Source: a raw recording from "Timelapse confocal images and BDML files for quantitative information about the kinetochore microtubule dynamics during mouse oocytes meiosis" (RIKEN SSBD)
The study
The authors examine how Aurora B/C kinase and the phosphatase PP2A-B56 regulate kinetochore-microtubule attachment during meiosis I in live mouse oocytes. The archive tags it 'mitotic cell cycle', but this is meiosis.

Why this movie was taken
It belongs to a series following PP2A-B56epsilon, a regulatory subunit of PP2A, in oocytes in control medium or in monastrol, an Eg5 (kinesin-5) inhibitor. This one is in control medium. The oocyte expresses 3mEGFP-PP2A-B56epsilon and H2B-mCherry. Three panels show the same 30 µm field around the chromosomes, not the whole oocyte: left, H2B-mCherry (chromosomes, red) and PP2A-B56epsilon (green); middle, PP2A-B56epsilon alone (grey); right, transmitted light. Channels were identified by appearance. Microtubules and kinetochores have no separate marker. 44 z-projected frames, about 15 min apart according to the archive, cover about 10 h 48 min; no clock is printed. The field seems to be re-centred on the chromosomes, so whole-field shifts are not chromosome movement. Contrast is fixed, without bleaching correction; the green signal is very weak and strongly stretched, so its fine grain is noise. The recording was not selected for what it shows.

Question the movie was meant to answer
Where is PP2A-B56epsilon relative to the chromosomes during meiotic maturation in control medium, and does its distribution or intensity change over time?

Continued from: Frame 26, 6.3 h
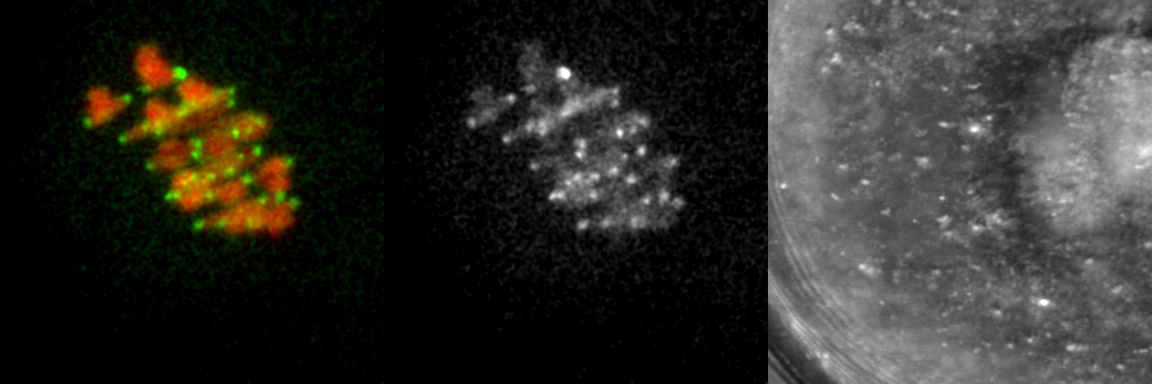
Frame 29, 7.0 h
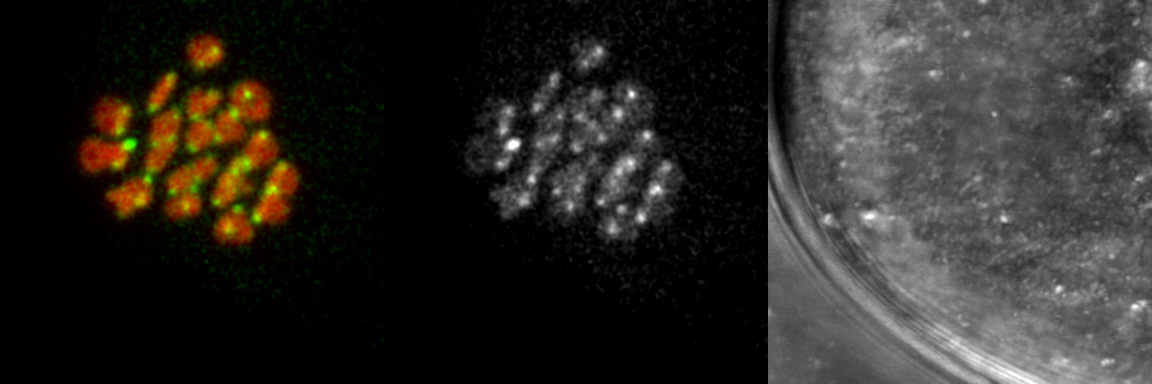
The bivalents have probably congressed into a plate, which then turned with the spindle toward face-on view. At 6.5 h they formed their tightest belt so far, about 6-7 µm thick at mid-belt and gently curved, with 3mEGFP-PP2A-B56epsilon along both faces, so the narrowing at 6.3 h was not just a fluctuation. The belt loosened in projection at 6.8 h. By 7.0 h about 18 evenly spaced bodies cover roughly 16 by 16 µm, many of them rounder or shorter, some with spots near their middles. Bivalents seen obliquely along the spindle axis would look like this, although real scattering cannot be excluded. Some of the earlier width changes may therefore also have been tilt.

PP2A-B56epsilon stays on probable centromeres and, more weakly, over the chromatin, without clear gain or loss, so alignment does not evict it.

The oocyte edge now lies only about 5-6 µm from the nearest bivalents. The granules around the chromosomes have hardly moved relative to them since 6.3 h, so most of the migration probably came earlier, and refocusing or turning of the spindle accounts for part of the edge's latest approach. In mouse oocytes this migration depends on actin.

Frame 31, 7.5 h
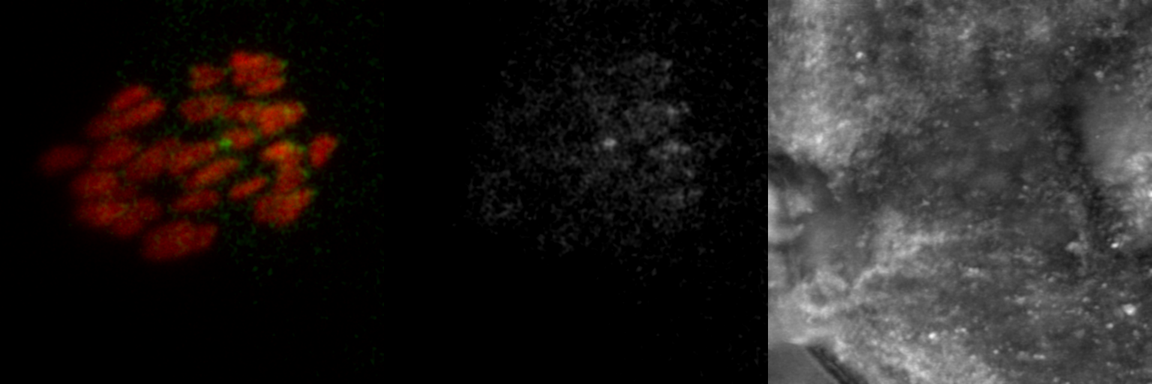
The homologous chromosomes are probably separating in anaphase I, seen obliquely along the spindle. At 7.3 h about 20 compact, evenly spaced bivalents lay in a disc, mostly small ones inside and larger ones at the rim, and many carried a close pair of 3mEGFP-PP2A-B56epsilon spots lined up in one shared direction. This supports the metaphase plate proposed at 7.0 h, with homologous centromeres seen nearly end-on. By 7.5 h more than 20 overlapping bodies are spread over about 23 µm, dimmer ones nearer the cortex. This would fit two dyad sets after separase cuts arm cohesin, releasing chiasmata, though no clear gap divides them and tilt remains possible. The nearby cortex has become folded and distorted, consistent with early polar-body formation.

The puncta were still strong at 7.3 h but have lost about two-thirds of their contrast by 7.5 h, with one spot standing out, and the weaker signal over the chromatin falls similarly. H2B-mCherry drops by only about a quarter, so probable release from chromosomes accompanies anaphase, perhaps as CDK1 activity falls, although depth or movement blur may exaggerate it. Pericentromeric cohesin could still be protected by undetected phosphatase or other PP2A-B56 isoforms.

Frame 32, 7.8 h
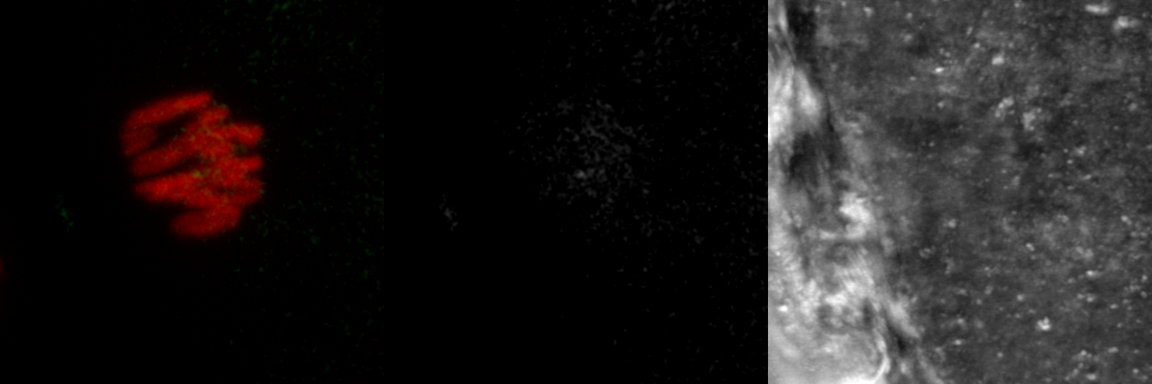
The oocyte has probably completed homologue segregation, and the chromosomes centred here are the set it keeps. Within one interval the roughly 23 µm spread has given way to a single compact group about 11 µm across, while a sliver of H2B-mCherry at the field edge, about 10 µm away on the cortical side, probably belongs to the set entering the polar body. This strengthens the 7.5 h anaphase reading over spindle tilt. Many dyads are now long, roughly parallel fingers reaching toward the cortex, as expected if centromeres lead inward and arms, freed of cohesin, trail.

The ruffled boundary now passing between the two sets fits polar-body cytokinesis, although a finished furrow is not visible.

3mEGFP-PP2A-B56epsilon has almost no puncta left, only a faint haze over the chromosomes, so its loss from centromeres persists rather than being blur in one frame. A weak speck near the boundary could be midbody-associated phosphatase or an aggregate. Sister centromeres should still be held by protected cohesin, which this frame cannot show.

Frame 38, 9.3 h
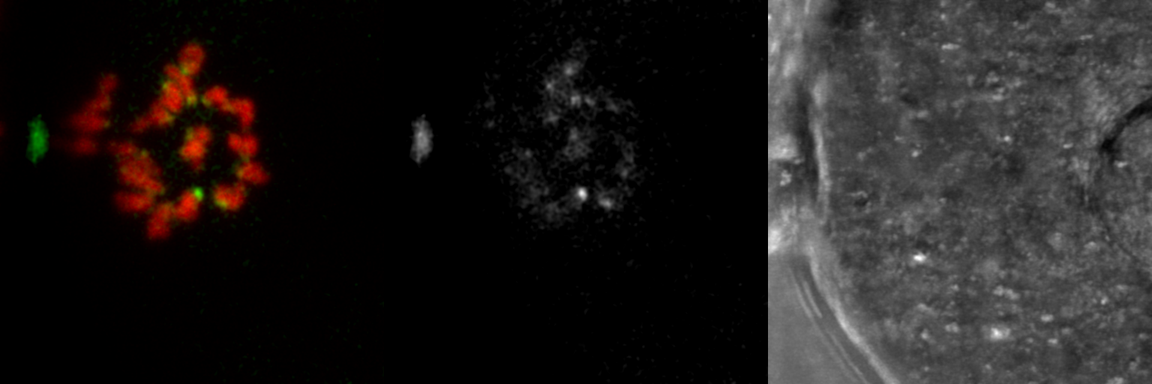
The oocyte has moved from anaphase I into what looks like prometaphase II, and its probable centromeres have regained PP2A-B56epsilon. Until 8.5 h the retained dyads stayed packed in a plate about 7 µm thick; they began separating by 8.8 h and now form a ring with inner bodies, about 15 µm across, with a few more trailing toward the polar body. No nucleus re-formed and chromatin did not decondense, as expected if CDK1 activity rises again. Assembly of the second spindle probably pushes the dyads apart, although rotation contributes to the ring view.

The first 3mEGFP-PP2A-B56epsilon puncta returned at 8.8 h as the dyads opened, and more followed by 9.0 h, so their anaphase loss was reversible, not bleaching. Many now lie on the ring's inner side, as if arms point outward, and one is about three times brighter than the rest. Renewed loading could stabilise new attachments or protect sister cohesion.

The weak speck proposed as midbody or aggregate was already a compact body by 8.0 h and was brightest at 8.8 h. At 9.0 h it lay between the two chromosome sets without H2B, and it is narrower by 9.3 h, making a midbody likely. The cortex has smoothed beside a membrane-bounded polar body, so cytokinesis is probably nearly complete.

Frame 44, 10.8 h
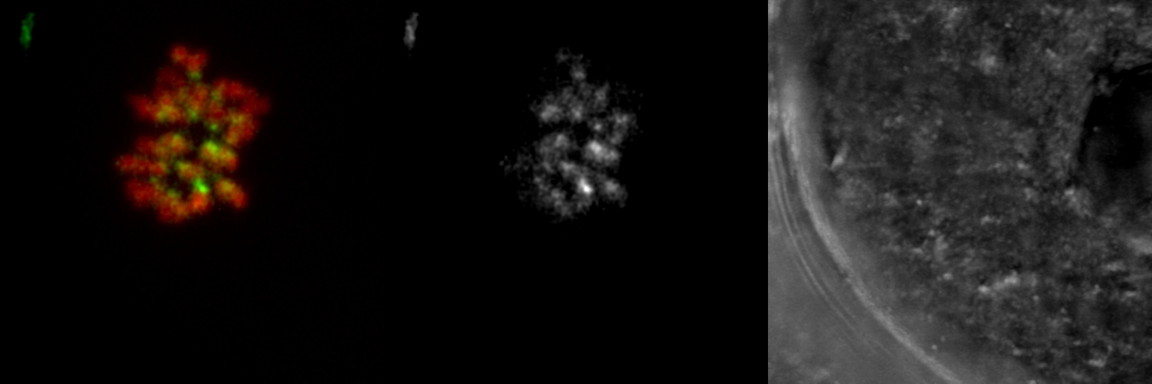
The oocyte is assembling its second meiotic spindle while PP2A-B56epsilon builds up on the dyads. The outlying dyads rejoined by 9.5 h, and a rosette with mostly radial rods formed by 10.0 h, as expected if inner centromeres engage microtubules while arms are pushed outward. By 10.8 h it has become a packed group of about 12 by 14 µm; this could be early congression or tilt. No sister separation or nuclear re-formation is visible.

3mEGFP-PP2A-B56epsilon strengthened most clearly from 9.8 h, despite expected bleaching, and spread from inner puncta into broader patches over chromatin. This could reflect pericentromeric spreading, perhaps through shugoshin, or overlap in projection. One bright spot stays with the inner end of the same dyad, fitting a centromere.

The midbody-like body faded by 10.3 h and then reappeared, probably by crossing the imaged depth. It now lies off to one side of the dyads, suggesting that the spindle moved or turned relative to the polar-body site.

Overall, PP2A-B56epsilon loads gradually in prometaphase I, leaves at anaphase I and returns in meiosis II.

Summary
The oocyte resumed meiosis, segregated its homologues and began meiosis II. At 0.0 h its nuclear envelope kept PP2A-B56epsilon away from the chromosomes; by 0.3 h the envelope had broken down. By 0.8-1.3 h the chromatin had resolved into about 20 compact bivalents, which spread, probably over an early microtubule ball. From 2.3 h they gathered into a mobile belt. Many became rods or triangles with phosphatase at opposite ends, as expected if opposing microtubule pulls on homologous centromeres are resisted by chiasmata. From about 3.8 to 6.0 h the chromosomes moved roughly 14 µm through the cytoplasm, probably spindle migration, before a tight belt formed at 6.5 h; it then probably turned toward face-on view near the cortex. Homologues probably separated by 7.5 h, and a compact retained set was clear by 7.8 h, with the other set going to a polar body. The dyads reopened from 8.8 h without re-forming a nucleus, as expected for entry into meiosis II, and were packed together again at 10.8 h, with no sister separation visible. Spindles and attachments were inferred throughout.

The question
The movie answers this partly. Localisation changes clearly: PP2A-B56epsilon is cytoplasmic and excluded from the nucleus at 0.0 h, diffuse after envelope breakdown, and punctate on many bivalents from 3.0 h. Puncta roughly triple in contrast by 5.8 h and remain strong at 7.3 h, while a weaker signal also grows over the chromatin. Both nearly vanish at 7.5-7.8 h, puncta return from 8.8 h, and broader patches form by 10.8 h. These gains cannot be bleaching. The monastrol oocyte, whose homologues do not separate, also loads puncta from about 3 h but keeps them to 10.8 h, so the loss goes with anaphase rather than time. The cytoplasmic decline could be bleaching, and a sudden drop at 4.8 h is instrumental, so total protein change is unresolved. The puncta are probably centromeric. In human mitotic cells this isoform sits mainly at the Sgo2-marked centromere (PMC6398977), but without a marker kinetochore and pericentromere cannot be separated here, nor can attachment be assessed. This is one oocyte per condition, expressing tagged protein.

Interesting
1. Chromosomal PP2A-B56epsilon falls abruptly around anaphase I, then starts to return within about 1.5 h. This suggests reversible binding, perhaps controlled by CDK1 or by BubR1 and shugoshin. I am confident of the loss and return, less so of the cause. Test: image it with cyclin B1 and centromere markers, and hold CDK1 active through anaphase.

2. A compact PP2A-B56epsilon body without H2B appears on the polar-body side by 8.0 h, is brightest at 8.8 h, lies between the chromosome sets at 9.0 h and is still present at 10.8 h. The undivided monastrol oocyte shows none. It could be a midbody pool acting in cytokinesis or abscission. Confidence is moderate; an aggregate remains possible. Test: label tubulin and MKLP1, and stain endogenous B56epsilon.

3. One spot appears before general loading (by 2.8 h), stays on the same end bivalent through prometaphase, and is still about twice as bright as typical spots near 7.0 h; one meiosis II dyad later carries a spot three to four times brighter than the rest. The monastrol oocyte also has one spot about twice as bright as its others for several hours. It could be a centromere with unusual satellite content or poor attachment, or an attached aggregate. Confidence in a centromere is moderate, in any cause low. Test: track it with CENP-C and a chromosome-specific probe across oocytes.

